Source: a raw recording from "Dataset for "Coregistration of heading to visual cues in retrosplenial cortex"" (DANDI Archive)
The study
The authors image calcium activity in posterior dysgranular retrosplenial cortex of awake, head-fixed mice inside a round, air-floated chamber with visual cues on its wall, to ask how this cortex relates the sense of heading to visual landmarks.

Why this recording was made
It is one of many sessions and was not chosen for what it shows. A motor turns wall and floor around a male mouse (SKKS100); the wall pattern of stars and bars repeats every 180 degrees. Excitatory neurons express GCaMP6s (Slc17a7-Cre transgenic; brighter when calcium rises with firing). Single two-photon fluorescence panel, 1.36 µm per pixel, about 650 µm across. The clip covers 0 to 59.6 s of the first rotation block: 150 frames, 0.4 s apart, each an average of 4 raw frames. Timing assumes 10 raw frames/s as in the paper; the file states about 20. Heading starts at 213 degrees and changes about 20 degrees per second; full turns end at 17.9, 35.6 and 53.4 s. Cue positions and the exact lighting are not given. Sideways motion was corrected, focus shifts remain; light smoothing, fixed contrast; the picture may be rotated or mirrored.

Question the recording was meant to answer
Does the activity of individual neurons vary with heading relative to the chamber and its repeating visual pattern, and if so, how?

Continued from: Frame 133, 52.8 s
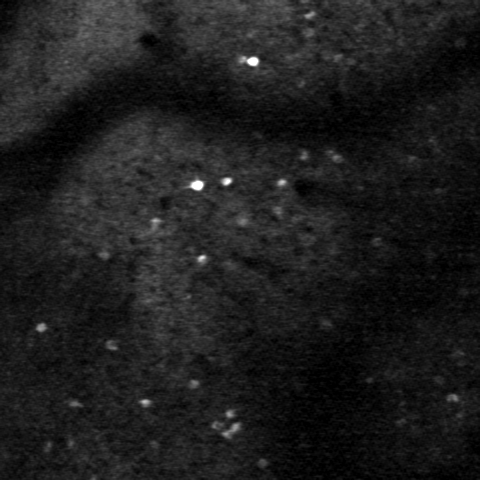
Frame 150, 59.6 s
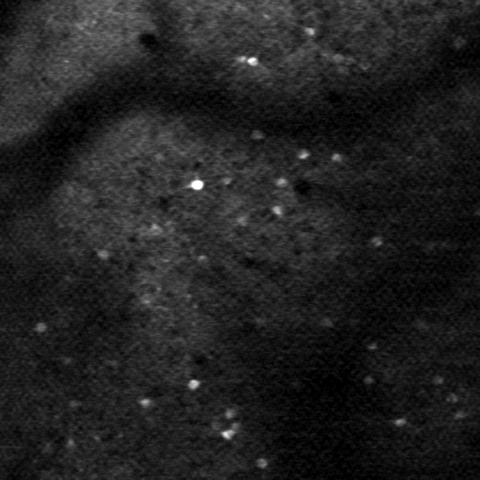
Two neurons probably stop firing and clear calcium: the dendrite-bearing cell's close neighbour and the cell below it both fade by 55.2 s and stay dim. When the dendrite-bearing cell extends its process at 56.0 s and shortens it again by 59.6 s, neither recovers, although the process then looks much as at 52.8 s. The neighbour loses half its signal in about 2.4 s after 52.0 s and goes on declining smoothly. This strengthens the case that its 51.2 s brightness included a real burst. If it follows the repeating pattern, its next rise would fall near 60 s, just past the clip.

The lower vessel-side neuron climbs gradually from about 57 s and is still rising at 59.6 s, half a turn after its 50.8 s peak. With its brightness at 39.6 to 41.2 s and near 31.6 s, this suits a 180-degree repeat. However, the climb is slow, its level is below the earlier peaks, its 35.6 s peak does not fit, and drift could contribute.

A neuron below the upright cell appears by 53.6 s and fades after 57.2 s, as after a burst, but may have crossed the focal plane. Three turns with shifting depth leave candidates, not established tuning.

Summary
Dysgranular retrosplenial cortex combines visual and head-direction input, and GCaMP6s reports firing in its excitatory neurons, smeared over tens of degrees during rotation. Only a few dozen cells stand out at once, and the bright set keeps changing. Much of that turnover is probably the brain moving in depth: many cells changed together and cell bodies and dendrites changed outline, abruptly near 4.4, 19.2, 32.0, 41.6 and 51.2 s, with returns near 7, 26 to 28 and 45 s.

Some changes are more likely calcium signals. A neuron far to one side doubled between 12.8 and 13.6 s, and the upright cell brightened at 15.6 s and between 27.6 and 28.0 s, all in unchanged outline while few other cells changed. The dendrite-bearing cell was bright until about 26 s, declined to about 29.6 s, stayed faint until 35.2 s, then was bright again. Its close neighbour jumped at 42.0 and 51.2 s, then faded by 55.2 s and stayed dim. The lower vessel-side cell was bright near 3.6, 31.6, 35.6, 39.6 to 41.2 and 50.8 s, and climbed again from about 57 s. At 3.6 and 35.6 s, neuropil and many cells rose together, perhaps through shared activity.

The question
The movie does not establish heading tuning; it offers only weak candidates. Four of the lower vessel-side cell's bright periods (31.6, about 40.4, 50.8 and 59.6 s) are roughly half a turn apart, as expected for a repeating wall pattern. Against this, it peaked off that rhythm at 35.6 s together with nearly a third of the cells, and rose only weakly near 13 s; near 22 s the plane was elsewhere. The close neighbour's jumps, 9.2 s apart, also suit a half-turn repeat, but both coincide with depth changes, and it is still dim at 59.6 s. The upright and side cells' responses fell at differing headings, and the dendrite-bearing cell was bright at all headings in turn one. Across about 100 cells, once- or twice-per-turn modulation is not clearly more common than chance. Three turns cannot separate heading, visual pattern, spontaneous firing and focus.

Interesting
1. The dendrite-bearing neuron may switch between long high and low states. It is bright at 0.0 and 10.8 s, faint in place at 32.0 s, and bright at 44.4 and 59.6 s. The low state lasted about 8 s and did not recur at the same headings, so behaviour or internal state could drive it. Surrounding vessels and neuropil looked almost the same during the low state and just after recovery, which argues against focus alone. The cell often exceeds the display range, so changes within the high state are hidden. Confidence is moderate. Imaging several depths with a calcium-independent red marker would exclude focus.

2. Four neurons within about 40 µm near the lower edge may share input. All are clear at 32.0 s, but two dominate at 10.8 s and one at 59.6 s. Confidence is low, because the plane cuts them differently. Depth-corrected correlations, compared with equally close pairs elsewhere, would test this.

3. Broad brightening may reflect arousal. Between 34.8 and 35.6 s about 30 of roughly 100 cells rose and almost none fell, unlike the mixed gains and losses of the abrupt depth shifts. Confidence is low, because neuropil also tends to brighten when the plane moves, and collected light may vary. Pupil and running records, together with the red marker, would help separate these.

